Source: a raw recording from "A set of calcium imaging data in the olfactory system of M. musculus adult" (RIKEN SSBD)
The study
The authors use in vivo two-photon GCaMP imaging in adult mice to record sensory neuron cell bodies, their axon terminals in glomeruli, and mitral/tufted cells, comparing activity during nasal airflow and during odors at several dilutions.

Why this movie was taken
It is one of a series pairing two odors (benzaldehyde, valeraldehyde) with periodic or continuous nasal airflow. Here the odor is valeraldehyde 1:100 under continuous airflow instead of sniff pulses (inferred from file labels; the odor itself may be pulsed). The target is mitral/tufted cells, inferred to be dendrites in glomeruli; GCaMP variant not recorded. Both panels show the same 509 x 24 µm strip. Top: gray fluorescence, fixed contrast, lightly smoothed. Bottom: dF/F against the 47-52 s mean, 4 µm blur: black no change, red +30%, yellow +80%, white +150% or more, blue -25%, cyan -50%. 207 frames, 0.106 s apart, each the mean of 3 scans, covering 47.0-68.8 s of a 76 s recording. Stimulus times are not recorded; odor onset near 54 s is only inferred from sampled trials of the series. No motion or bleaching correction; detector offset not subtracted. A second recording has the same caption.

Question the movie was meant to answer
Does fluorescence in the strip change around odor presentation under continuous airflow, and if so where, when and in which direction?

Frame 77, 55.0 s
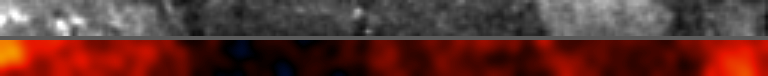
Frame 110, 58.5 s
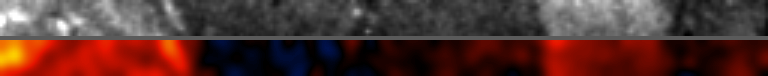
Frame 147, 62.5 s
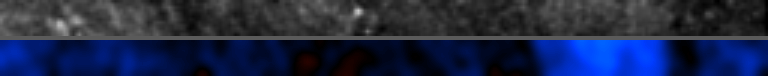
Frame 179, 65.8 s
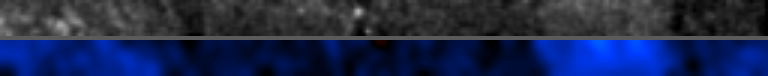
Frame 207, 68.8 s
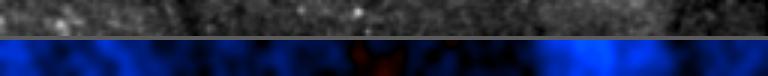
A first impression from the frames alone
After the odor response the glomerulus falls well below its pre-odor calcium and stays there for 8 s. Within about a second of the last transient, GCaMP in this sharply bordered domain falls to roughly 20-25% below baseline. It stays low to the end with only slight easing, and its raw brightness sinks close to that of neighbouring tissue. Much of its resting brightness therefore probably reflected ongoing activity, perhaps airflow-driven, that is lost after the odor. Tissue next to it near the puncta stays within about 5% of baseline, which argues against uniform bleaching. The offset is not subtracted, so the true fractional loss is larger. Lost sensory drive after adaptation, lasting inhibition, intrinsic adaptation of the tufts or a change in airflow could each explain it; the movie does not decide.

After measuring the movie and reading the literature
Resting calcium falls after one odor stops
When valeraldehyde pulses stopped, one smell-processing unit in the mouse olfactory bulb fell abruptly below its resting calcium glow and only partly recovered in 8 seconds, in 3 of 3 valeraldehyde recordings, while 0 of 3 benzaldehyde recordings showed that abrupt fall; the cause was not tested.

Three limits come first. No no-odor trial or airflow log exists. The benzaldehyde files all precede the valeraldehyde files, so odor and session order are confounded. And the size of any percentage depends on an unknown detector offset.

Within those limits the fall is real. After the last valeraldehyde peak at 60.2 s, calcium signal in the bright glomerulus drops below its pre-odor level by 61 s and eases only slightly to the end. The loss is 24% in color, which includes offset, and about 50% in grey with the black level removed; the truth lies between. It exceeds every sham step, follows the glomerulus border, and occurs with steady puncta, no lateral shift, no repeated frames and no clipping to black. Averaging, blur and color scaling could alter its size but not create the step.

It repeats in 3 of 3 valeraldehyde movies, under both airflow modes, and an abrupt step is absent in 0 positive of 3 benzaldehyde movies, also with whole-sniff-cycle windows. This makes a general valve or airflow change at that clock time unlikely, as does continuing sniff-rate modulation after odor in movie 130. The contrast is not clean. All three benzaldehyde movies sag later by 13-24%; two have a positive tail that could hide a dip; in the third the odor hardly drove the glomerulus.

The reader's contrast with neighbors is too strong. A dim domain at the right falls by 43% in grey and the left ones by 21-25%. Other domains undershoot after benzaldehyde, for example C by 30% in 129. Undershoot is thus common in this strip, and selectivity for valeraldehyde belongs to one glomerulus only. This movie's baseline was also sliding before odor, which could account for its late level. An apparent constant 45% loss across the three movies vanishes with another offset, so no gain mechanism can be read from it.

That much resting brightness is activity is likely but inferred. Calibrated by black level, the resting signal varies about fourfold over six movies while the gap beside it does not; puncta agree in four movies and disagree in the two periodic ones. That the activity is airflow-driven is not shown.

Seen: an abrupt fall below rest in one glomerulus, 3 of 3. Untested: cause. Sensory adaptation, inhibition and tuft adaptation remain equal candidates. The nearest opened paper, PMC13066794, already reports that ON-responsive mitral/tufted glomeruli are suppressed for seconds after odor; PMC13116878 describes basal glomerular activity. What is left is one example with variable resting signal under controlled airflow. The source paper could not be read.

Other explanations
1. Airflow or valve step at about 60.5 s. Against: 0 of 3 benzaldehyde movies show the step at the same clock time; sniff-rate modulation continues after odor in periodic movie 130 (1.65 Hz amplitude 0.26 post vs 0.22 pre) and returns in 135. Not excluded: a fault of the valeraldehyde line, or flow in the continuous trials, which has no readout after odor. About 10%.
2. State or session-order effect, with later movies being the valeraldehyde ones: not excluded, since order and odor are confounded. It would explain the split but still needs an odor-offset event. About 10%.
3. Slow decline of an elevated resting state: contributes in 132 (-2.8%/s), not in 133 or 135. About 5% as the main cause.
4. Bleaching, drift or focus: puncta -5%, shift <=0.1 display px, domain-shaped loss, partial recovery. About 3%.
5. Hemodynamic absorption: expected vessel-shaped or diffuse, not a half-second domain-bordered fall (inference). About 2%.
Within the odor-aftereffect reading, three mechanisms stay open and no measurement here favors one: sensory-neuron adaptation or after-suppression, lasting GABAergic inhibition, intrinsic tuft adaptation.

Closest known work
Nearest: PMC13066794 (opened, passages read). Two-photon imaging of M/T dendrites in glomeruli of Thy1-GCaMP6f mice; ON-responding glomeruli are suppressed after odor, ON and OFF anticorrelated, persisting for seconds or longer. Same: cell type, sign, time scale. Differs: population, trial-averaged dF/F; no controlled nasal airflow in the passages read. It cites Patterson 2013, PNAS (odor afterimage), not opened.
PMC13116878 (opened, passages read): glomerulus-specific basal calcium in awake mice, driven by OSN spiking, airflow and cholinergic input, removed by TTX. Differs: maps stable over days, Twitch-2B, no seconds-scale dip in the passages read.
PMC4585128 (opened, passages read): habituation after 30 s odor reflects reduced peripheral input; concerns test responses, not resting level.
PMC6397952 and PMC3578271 (search hits only): concentration-decrement and offset responses.
Left as new: only an example, in one glomerulus, with the dip under both continuous and periodic artificial airflow and variable resting signal.

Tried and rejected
Proportional (multiplicative) loss: constant only with this black point; withdrawn. Exclusivity to the bright glomerulus: rejected (E, A, B also fall). Odor selectivity as a rule for the strip: rejected (B, C, E undershoot after benzaldehyde). Any strong drive gives a prompt dip: not supported in 128 (+126% odor mean, +21% after), though its decay tail could mask one. General airflow stop: unlikely. Bleaching, drift, repeated frames and clipping: rejected. Raw grey across movies: unsafe because contrast seems scaled per movie, so a black-level calibration was used, with its own failure for puncta in the two periodic-flow movies. Light spill as the cause of E's loss: thought unlikely because the gap loses less in percent, not tested formally.

